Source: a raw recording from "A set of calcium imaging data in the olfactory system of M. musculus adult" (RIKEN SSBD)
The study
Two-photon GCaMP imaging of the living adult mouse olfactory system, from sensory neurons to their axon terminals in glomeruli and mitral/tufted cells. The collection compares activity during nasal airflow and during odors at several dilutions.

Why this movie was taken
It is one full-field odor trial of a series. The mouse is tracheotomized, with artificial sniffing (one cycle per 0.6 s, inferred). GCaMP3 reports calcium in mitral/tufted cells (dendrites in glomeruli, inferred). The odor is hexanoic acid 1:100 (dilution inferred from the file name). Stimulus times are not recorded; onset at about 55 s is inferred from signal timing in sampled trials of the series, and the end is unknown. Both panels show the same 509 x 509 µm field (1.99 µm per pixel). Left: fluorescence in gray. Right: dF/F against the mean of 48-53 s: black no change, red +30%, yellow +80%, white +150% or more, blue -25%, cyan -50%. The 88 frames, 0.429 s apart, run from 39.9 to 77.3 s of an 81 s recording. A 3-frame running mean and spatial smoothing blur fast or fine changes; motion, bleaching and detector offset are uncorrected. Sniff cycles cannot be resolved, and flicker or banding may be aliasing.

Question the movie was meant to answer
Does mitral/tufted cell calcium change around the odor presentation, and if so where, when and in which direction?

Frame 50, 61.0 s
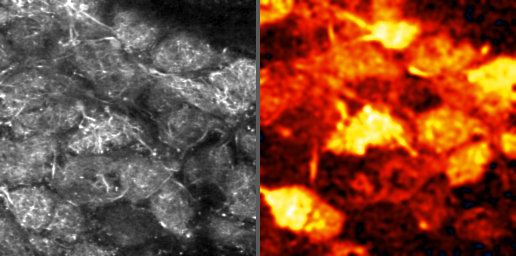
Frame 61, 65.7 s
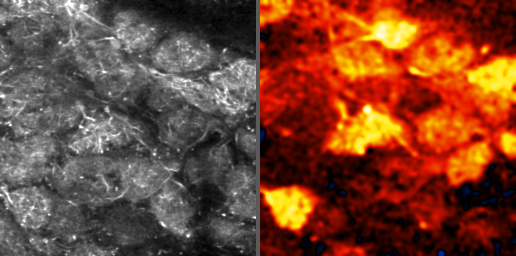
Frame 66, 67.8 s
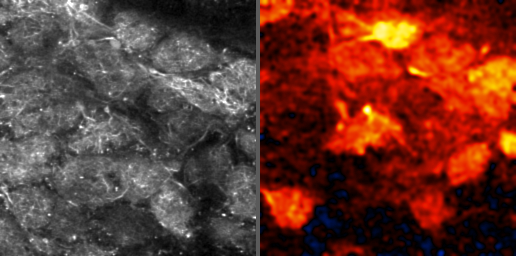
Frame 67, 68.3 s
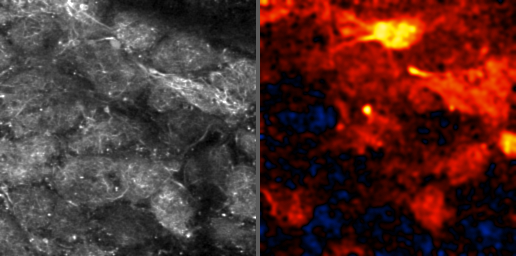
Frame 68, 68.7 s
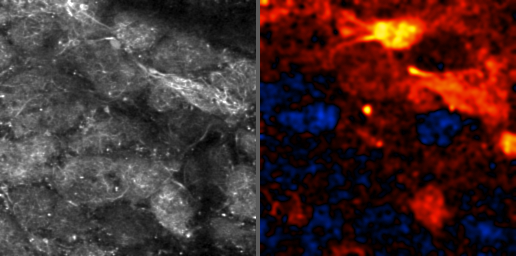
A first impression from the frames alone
One glomerulus switches on late, off during the odor, slightly below baseline, then on again. Seen: it is recruited from about 58 s, peaks near +65% around 61.4 s and is at about +13% by 65.7 s, while the rounded glomerulus it touches stays near +85%. Tissue at the same place then carries weak negative signal around 67.4-70.9 s (about -4%), and from about 74.3 s it rises again to about +12-15% and appears in raw fluorescence. The collapse comes before the shared offset near 67 s, so stimulus end does not explain it. The notes treat the negative patches and the re-emergence separately. Inference: a slow local cycle of excitation and inhibition, or spontaneous up/down activity loosely reset by the odor. The negative phase is inside resting variation, so only the on-off-on sequence is firm.

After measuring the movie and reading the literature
A late, brief, returning glomerulus response, different each trial
In one odor trial a single processing unit of the mouse smell centre lit up about 3 seconds late, went dark while its neighbours stayed on, and glowed again weakly after the odor; in two matched trials it was again late, but weaker and slower, and it did not show the dark gap or the return.

Tests that came out against the claim, or could not be run, come first. The on-off-on sequence appears in one glomerulus in 1 of 3 trials of the same field and odor, and in 0 of 2 companions. Losing most of the signal before odor offset is common here (22 of 137 tiles in this movie), so the early collapse is not special by itself. Blank trials, stimulus times, sensory-input imaging and a longer recording do not exist for this test. Trial order is taken from file numbers.

What is seen is firm. A glomerulus is where mitral and tufted cell dendrites collect input from one receptor type. Most here switch on at about 55.4 s and the shared offset is near 67 s. One, about 73 µm wide, starts at about 58.5 s, peaks at 61 s (+84%, or +68% above its surround), falls by half by 64.4 s, dips to -6% and returns to +20% at 76.4 s. Both halves of the region, its far edge, and a fine process above it follow every phase; first and late patches share 922 pixels. A single criterion picks three tiles, all on this glomerulus. Drift is at most 0.1 pixel. The 3-frame running mean can blur edges by about one frame, not create events lasting seconds; the gray panel's fixed contrast makes absolute percentages approximate. The excerpt stops near 77.3 s, which hides the end of the return.

In the companions the same glomerulus is again late (t20 59.3 and 61.0 s), weaker (0.40 and 0.33), and outlasts the offset. In file 9 its peak follows the offset with a small step up, so an off response may be mixed in. No event above 0.04 occurs in about 45 s of pre-odor time, which speaks against free-running cycling. One other region is recruited earlier over the trials, an off-responder loses its during-odor signal, the strongest glomerulus is unchanged, and the typical tile does not shift. Delivery alone explains this poorly.

My reading (inference) is odor-evoked late excitation that varies between presentations. Adaptation, inhibition and rebound are untested causes. A slow cycle is possible but rests on one event and a part of a second.

The record has no paper and the likely source was not found. Nearest opened is PMC8474650: on-plus-off responses, and slow rises replaced by suppression on later pulses. PMC8059884 reports slow and biphasic input, including to hexanoic acid. What remains new is one glomerulus's late, lost and returning sequence in one trial.

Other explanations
1. Slow intrinsic cycle or spontaneous activity loosely reset by odor, about 15%. For: return about 7-9 s after offset with a dip between; no other tile does this. A small bump at about 75.6 s in file 8 (0.07 to 0.12) is at a similar time but fails the criterion. Against: no event above 0.04 in about 45 s of pre-odor time; no cycle in 2 of 2 other trials. One and a partial second event cannot show a cycle.
2. Odor delivery or sniff differences alone, about 7%. Against: steepest onset 55.4 s in all three movies; central glomerulus 1.96-2.07 in all; median t50 shift of 126 responding tiles is 0; the top-middle region gets earlier while this glomerulus gets later. Not measured directly: no stimulus or breathing trace.
3. Two overlapping structures or cell groups, about 3-5%. Against: patch overlap, both ROI halves and the process show all phases. Different cells within one glomerulus cannot be excluded.
4. Motion, focus, scatter, display or averaging artefact, below 2%. Scatter does explain the step of 0.07-0.12 at 56-57 s, which matches the ring.
The return alone may be a delayed off or rebound response; not separable from rival 1.

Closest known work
PMC8474650 (opened, passages read), the nearest: mitral/tufted glomeruli, two-photon, repeated odor pulses. Same: 28/500 with on and off responses; 18/500 with slow increase to the first odor and suppression to later ones. Differs: pulses in a train, with a 6 s interval. Left as new: late start, loss during odor and return after it in one trial, in one glomerulus.
PMC8059884 (opened, passages read): glutamate onto mitral/tufted dendrites. Same: slow facilitating rises (hexanoic acid is an example in Fig. 3C), biphasic 26/748; at high concentration strong glomeruli adapt and slowly increasing responses appear in weak ones. Differs: 2 s pulses in the passage read; no return phase.
PMC4585128 (opened, passages read): habituation after 30 s odor, uniform across glomeruli and peripheral; differs from the non-uniform changes here.
PMC11908152 (opened, passages read): concentration-dependent intra- and interglomerular inhibition; concerns amplitude, not late sequences.
PMC3610170 (opened, passages read): trial variability correlated across glomeruli in awake mice; here glomeruli change in different directions.
PMC6367436 (not opened, abstract opening only): sparse lateral inhibition from unorganized glomeruli.

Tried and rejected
Separate structure for the late rise: rejected by overlap, ROI halves and the process. Drift or splice: rejected. Scatter: rejected for the main transient, accepted for the small early step. Fixed on-off-on program: not repeated, 0 of 2. Early loss before offset as a special feature: rejected, common in the field. Field-wide shift of latencies over trials: rejected, median 0 of 126 tiles. One inhibiting partner: top-middle decays as the neighbour returns but the rise phases overlap. Exact inversion of the colour panel was not completed; colour sums gave the same order.

